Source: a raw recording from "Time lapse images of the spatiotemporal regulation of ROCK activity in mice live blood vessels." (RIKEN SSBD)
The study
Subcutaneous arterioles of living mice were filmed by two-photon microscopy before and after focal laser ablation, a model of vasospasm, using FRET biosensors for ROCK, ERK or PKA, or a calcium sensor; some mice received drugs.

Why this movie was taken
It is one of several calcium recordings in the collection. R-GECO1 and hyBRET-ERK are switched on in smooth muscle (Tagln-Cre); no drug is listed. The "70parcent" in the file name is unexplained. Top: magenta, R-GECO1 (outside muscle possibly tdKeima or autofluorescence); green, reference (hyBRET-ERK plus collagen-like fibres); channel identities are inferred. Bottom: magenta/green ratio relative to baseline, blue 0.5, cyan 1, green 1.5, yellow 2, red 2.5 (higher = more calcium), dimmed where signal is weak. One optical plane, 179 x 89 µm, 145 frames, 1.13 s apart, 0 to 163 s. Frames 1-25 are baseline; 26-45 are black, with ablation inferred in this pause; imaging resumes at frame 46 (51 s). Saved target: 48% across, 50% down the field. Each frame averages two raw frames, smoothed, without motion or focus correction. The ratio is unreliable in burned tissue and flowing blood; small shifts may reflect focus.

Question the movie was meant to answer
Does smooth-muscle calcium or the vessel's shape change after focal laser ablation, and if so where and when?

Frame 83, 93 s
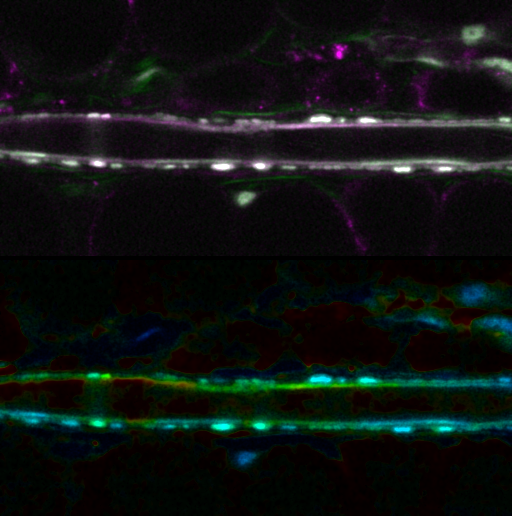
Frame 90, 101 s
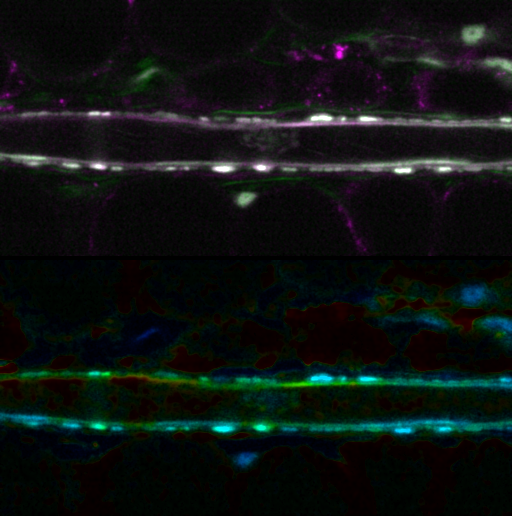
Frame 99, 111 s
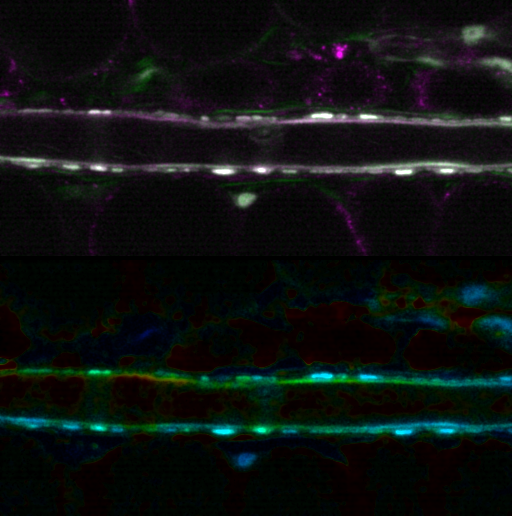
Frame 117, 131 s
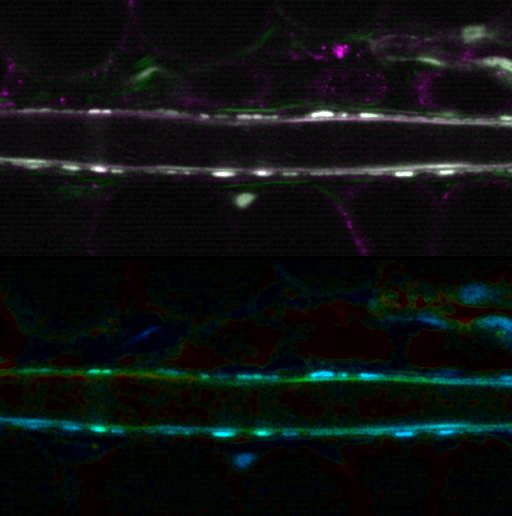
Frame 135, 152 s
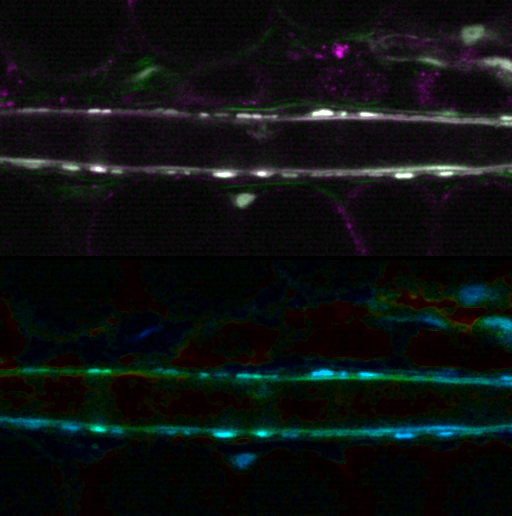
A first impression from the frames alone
One lesion repeatedly grows and sheds an intraluminal mass, with no new constriction or calcium wave. Frames: textured masses appear at the same lining site and vanish at about 91, 103, 116, 126 and 156 s, with smaller tufts between. Most larger losses are 11-15 s apart. The lumen keeps widening and the muscle R-GECO1 ratio keeps easing through every cycle. Established: laser-injured arterioles can form embolising platelet thrombi. Inference: recruitment and flow drag act as a relaxation oscillator, and after the first response the muscle appears unresponsive to whatever each new clot releases. That refractoriness is the less expected part, because activated platelets can release constrictors such as thromboxane and serotonin. Only a few cycles are visible, so regularity is not proven, and platelet identity is unconfirmed.

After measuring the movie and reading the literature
Injured arteriole repeatedly grows and sheds clot-like masses
After a presumed laser burn, a small artery in a living mouse grew and lost a clot-like mass at the same spot five times while it relaxed, and a second of four filmed arteries lost two such masses; that the masses are platelets, or that the muscle had become unresponsive, was not tested.

What cannot be tested comes first. The film has no platelet label, focal stack, flow measurement or second stimulus. It cannot show what the masses are, why they detach or whether muscle is refractory.

The masses themselves are real. In the given movie, five large losses occur at about 90, 102, 116, 126 and 156 s. Between them a textured mass regrows from the same point on the upper wall. Three of the five show material displaced downstream; the other two leave between frames. Before ablation the same box is nearly empty. Averaging two frames and viewing one plane can blur or hide a detachment, but neither readily produces repeated anchored growth with downstream displacement.

Movie 7b shows two more losses and a third mass growing; 1a and 5b show none by eye. That makes two of four vessels. An automatic rule also fires in the 7b upstream control and in the hazy 5b lumen, so the count relies on inspecting frames as well. The likeliest explanation is an embolising thrombus. Platelets and flow drag are inferred. Intervals of about 12, 13, 10 and 30 s do not establish an oscillator.

In 6b the target dilates from about 8.5 um to 20.6 um, past its 15.3 um baseline, while the muscle ratio falls. None of five wall segments shows a ratio change locked to the losses; the detection limit is about 3-5% in four segments and 10% in one. This supports no detectable response, not refractoriness: no constrictor was measured, and flow could remove it.

Movie 7b limits the phrase 'no new constriction'. At frames 105-107 the downstream vessel narrows by 10-15%, and its wall ratio changes by about 1% or less. Smaller narrowings follow. Pressure loss behind a partial obstruction could explain them, but the evidence is mixed. An equally large mass at frames 112-116 brings no narrowing, and one narrowing persists after a mass leaves. Upstream widening disappeared on detrending, and apparent blood stasis was a wall-edge artefact. Movement through the plane remains possible.

The record does not mention clots, and the paper was not found. PMC10771506 already describes embolisation in laser-injured mouse arterioles. What remains new is simultaneous muscle calcium and diameter in this vessel bed. Its value is chiefly a caution for the vasospasm model: clots enter the lumen being measured. Platelet label, P2Y12 blockade, line-scan flow and a stimulus given after recovery would decide the remaining questions.

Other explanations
1) Wall flap or focus change (about 5%): could give recurrence at one point, but not rightward displacement in 3 of 5 losses or the 7b sweep-off. Not excluded for small tufts; no z-stack.
2) Leukocyte/red-cell clump or muscle and endothelial debris as main component (about 15%): bright bodies do pass at frames 69-72 of 6b; later masses are dim, porous and regrow.
3) True relaxation oscillator (about 15%): intervals of about 12, 13, 10 then 30 s do not separate it from irregular detachment.
4) 7b narrowing: passive pressure fall (about 45%); movement or rolling of the vessel through the plane (about 30%), with tissue above moving 0.4 px or less but tissue below registering poorly; active contraction without visible calcium change (about 15%). Against the passive reading: no narrowing with an equally large in-plane mass, and narrowing outlasting one loss. The true three-dimensional obstruction is unknown.

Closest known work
Nearest opened: PMC10771506 (passages read), laser-injured mouse cremaster arterioles with clot growth, deformation and embolisation described as discrete rapid volume loss under flow. Same: vessel type, laser injury, shedding. Differs: labelled platelets and flow modelling; no muscle calcium in the passages read. Left as new: simultaneous muscle R-GECO1 and diameter during repeated shedding in a subcutaneous arteriole.
PMC2853564 (passages read): emboli counted from thrombi on ruptured mouse carotid plaque, affected by P2Y12 blockade. Differs: vessel, injury, no muscle calcium in passages read.
PMC4561902 (passages read): ADP-induced thrombus in a mouse cerebral venule grows, then flows downstream. Differs: venule and minutes.
PMC6291976 and PMC3788741 (passages read): laser-injured arterioles with platelet accumulation; repeated shedding not found in passages read.
PMC4188025 (abstract only): arteriolar muscle calcium in mice, no injury clot.
Older rabbit mesenteric work on repeated embolisation is memory only and was not retrieved.

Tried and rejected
Upstream widening in 7b, claimed in my first version, does not survive detrending and is withdrawn. A tight link of clot size to downstream diameter is also withdrawn. Stalled blood in 7b: texture correlation of 0.66 fell to 0.27, 0.23 or vanished in smaller boxes, so it was wall-edge leakage. 7b columns 290-370 were rejected because the mass or mis-tracked wall entered the measurement. Dips at 380-420 in 6b are tracker flips, absent next door. Texture SD was contaminated by wall edges. The automatic loss rule was not specific enough to count alone.
DATA HANDLING: each frame averages two raw frames, so a mass that moves between them is doubled or faint (probably the vertical edge in 7b frame 120) and sub-second detachment is unresolved. Smoothing may make cells look like a porous mass. A single plane can hide attachment or make a mass vanish out of plane. None of these readily creates anchored growth over several seconds with displacement in repeated cycles. Ratios come from an 8-bit movie after inverting gamma 0.7 and excluding clipped pixels, so they are relative only. The dark gap hides ablation and the first response.

